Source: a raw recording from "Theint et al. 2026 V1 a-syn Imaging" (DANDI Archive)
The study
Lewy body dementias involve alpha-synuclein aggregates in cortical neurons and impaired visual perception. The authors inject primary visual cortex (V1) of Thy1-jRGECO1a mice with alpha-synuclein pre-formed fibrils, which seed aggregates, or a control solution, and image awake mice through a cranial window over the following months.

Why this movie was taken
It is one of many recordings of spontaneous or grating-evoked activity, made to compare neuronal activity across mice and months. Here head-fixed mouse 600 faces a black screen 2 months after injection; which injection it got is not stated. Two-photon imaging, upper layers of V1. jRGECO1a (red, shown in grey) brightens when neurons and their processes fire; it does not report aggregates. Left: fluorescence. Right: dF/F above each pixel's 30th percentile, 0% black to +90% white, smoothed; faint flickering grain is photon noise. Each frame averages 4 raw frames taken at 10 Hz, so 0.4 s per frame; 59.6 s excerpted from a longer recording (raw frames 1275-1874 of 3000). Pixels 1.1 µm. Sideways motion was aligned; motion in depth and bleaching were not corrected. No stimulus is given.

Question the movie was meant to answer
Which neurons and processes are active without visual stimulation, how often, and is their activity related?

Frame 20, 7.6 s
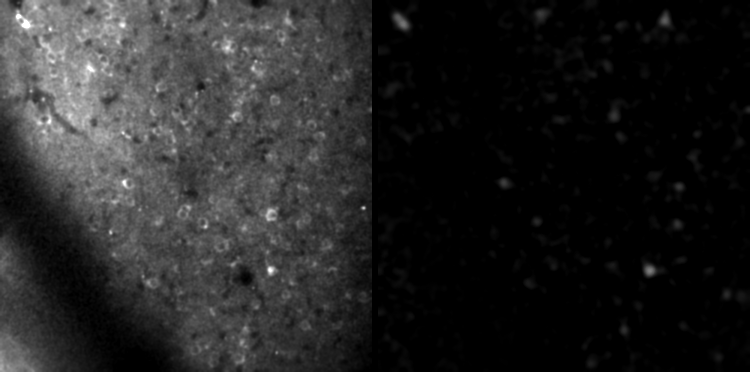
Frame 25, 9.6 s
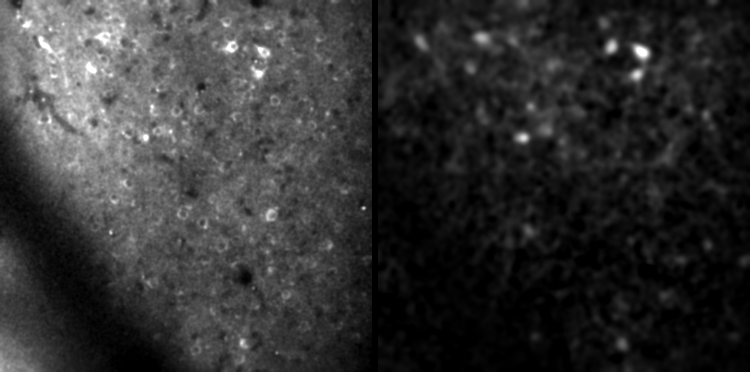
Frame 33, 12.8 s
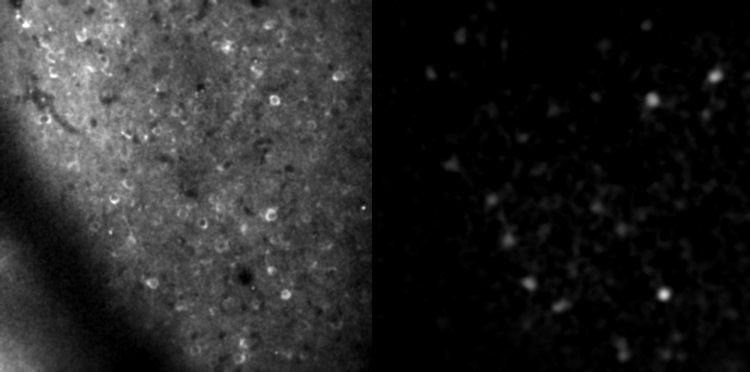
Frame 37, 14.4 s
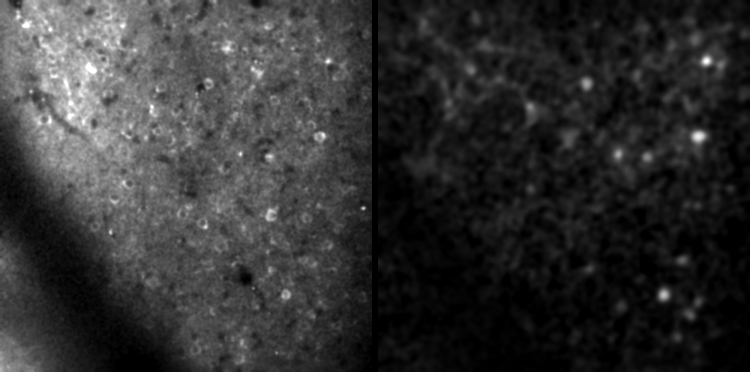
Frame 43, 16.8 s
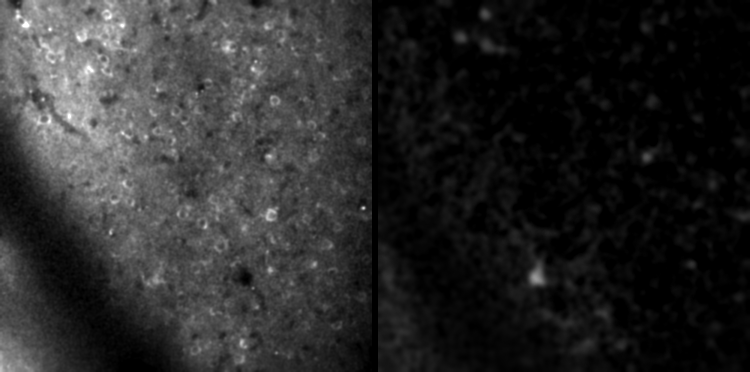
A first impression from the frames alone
A quiet-preferring neuron: active when the neuropil is quiet, and a dark hole during population rises. The compact cell is raised mainly in sparse frames (4.8, 7.6, 20.4, 23.6, 35.6, 40.8, 52.4, 54.4 s). In several shared rises (about 10.0, 11.6, 15.2, 26.4, 47.6 and 57.6 s) its place looks like a dark gap in a brighter neuropil, so it falls to or below its own baseline while its surroundings rise. The notes call it merely independent of the population; this suggests negative coupling. Known: V1 neurons vary widely in population coupling, and some are suppressed by arousal or by inhibition that rises with network activity. Inference: this cell may be inhibited by the shared drive. The main rival is focus: a small bright cell could leave the focal plane whenever an event comes with a depth shift.

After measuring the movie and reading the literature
One neuron often brightens when its neighbourhood is quiet
In one minute of recording, a small bright nerve cell in a mouse's visual cortex had slow bright spells that tended to fall when the tissue around it was quieter, but at individual bursts of surrounding activity it was no dimmer than chance, and cells that prefer quiet states are already known there.

The claim as written, a cell that goes dark during population rises, fails event by event. At 11 neuropil peaks the cell is below its median in 6 and clearly low in 3; at 12 troughs it is above its median in 4. Frame by frame the correlation is -0.14 and not significant, and the quietest frames are not its brightest. During the largest rise, 36.8-38.4 s, it is above baseline. The decisive tests, running and pupil records, the other 2400 raw frames, repeat sessions and a z-stack, cannot be run here.

What is seen is narrower. The cell is real and strongly active, varying about twofold. All 8 named sparse frames are 30-69% above baseline, and 4 of 6 named holes are real falls of 6-15%; two are only 3%. Smoothed over about a second, its trace runs opposite to the neuropil (r=-0.50, p about 0.01), to other cell bodies and to the fraction of active cells. The effect is strong in the first half-minute (-0.80) and not significant in the second (-0.27, p=0.19). It is one of 2 among 157 cells with slow r below -0.2. Corrected for 36 active cells searched, it has p=0.10; the pair has p=0.006.

Could processing produce it? The dF/F panel clips at the 30th percentile and so exaggerates the holes, but the correlations come from the left panel. Averaging four frames blurs fast events and does not create opposite slow trends. The 60 s excerpt is the main weakness: it holds only five slow bouts of this cell, 3 of them in the quieter half. Focus is unlikely: the soma keeps shape and place as it brightens. Regressing out sharpness proxies nevertheless weakens slow r to -0.35, p=0.04.

Cause is untested. The trough is flat from -0.8 to +0.8 s, so nothing points to inhibition by the shared drive. By inference, the cell follows another brain state; V1 excitatory cells that fire in inactive periods are known (PMC9279161), and a fifth of visual cortical neurons fall at fidgets. This line labels mostly projection neurons, so the cell is probably excitatory. Chance alignment is almost as likely (45% against 42%).

Across five other movies 2 of 217 active cells qualify, both in one mouse, fewer than uncoupled cells would give. This field is not in the mouse's two later movies. The paper could not be opened, and the injection is unknown, so nothing here bears on synuclein. Nothing is left as new beyond one example.

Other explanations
1. An independent cell ('soloist') with slow bouts that by chance misaligned with population changes; about 42%. For: raw p=0.13; corrected p=0.10; second half not significant; 6 of 11 peaks; only 3 of 5 bouts in the quieter half; the cell was picked because it looked anti-correlated. Against: slow p about 0.01; all three thirds negative after smoothing (-0.74, -0.47, -0.37); two such cells in one field, p=0.006.

2. Focus or motion; about 5%. For: the global signal correlates with a sharpness proxy (-0.70, partly mechanical), the proxy has slow r=0.28 with F, and regressing proxies out weakens slow r to -0.35, p=0.04; the bright spot on the process has slow r=-0.34 with F. Against: centroid moves <1 px, width 3.1-3.6 px while brightness goes 557-878; residual shift sd 0.2 px; nearby process spot and speck have raw r of +0.01 and -0.05 with F; hole contrast r=-0.04.

3. Display and processing; about 5% as the whole explanation. The dF/F panel clips at each pixel's 30th percentile, so a cell that is often bright looks black 30% of the time by construction. This exaggerates the holes but not the r values, which come from the left panel.

4. Inhibition by the shared drive, or an effect of pathology: about 3%; not excluded, no positive evidence.

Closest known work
Nearest, opened in passages: PMC9279161. Two-photon of mouse V1; some excitatory cells have negative weights on the first principal component and fire in inactive periods, others in aroused ones. Same: area, method, spontaneous activity, opposed subpopulations. Differs: running and pupil measured, green indicator, many cells, grey screen, no synuclein. Left as new: nothing but one unlabelled example in a red-indicator mouse facing a black screen.

PMC9512619 (opened in passages): 21.3% of visual cortical neurons are 'depressed' at fidgets, 12% active, 13.9% phasic. Same: a minority falls while others rise. Differs: aligned to behaviour.

PMC13171287 (opened in passages): soloists and choristers, macaque V1/V4. Same: weak coupling. Differs: species, electrodes, task.

PMC5030095 (opened in passages): in darkness excitatory V1 cells largely do not respond to locomotion; this weakens a simple running account here.

PMC6557841 (opened): cell-type-specific network coupling in superficial V1; my search words found no relevant passage.

PMC6181368 (opened in passages): Thy1-jRGECO1a labels mostly projection neurons; GABAergic cells generally not accessible.

PMC8643497 (search opening only): cortical dysfunction in vivo in a synuclein seeding model; not opened.

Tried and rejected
ROI 8 px too low gave a false r=+0.55; discarded. Full neuropil subtraction gives -0.27 but partly mechanically; not relied on. Vessel width as an arousal proxy: no clear relation to F (edge r=0.08, slow 0.23; hole area 0.09). One ensemble of the two anti-coupled cells: raw r=0.28 (p=0.03) but slow partial r given neuropil 0.09; not supported. Another active cell (x298, y122) correlates better with the target (0.35, slow 0.49) yet is not itself anti-coupled (slow -0.06). Same-field matching across sessions: failed by eye and by registration. One script failed on a missing module.

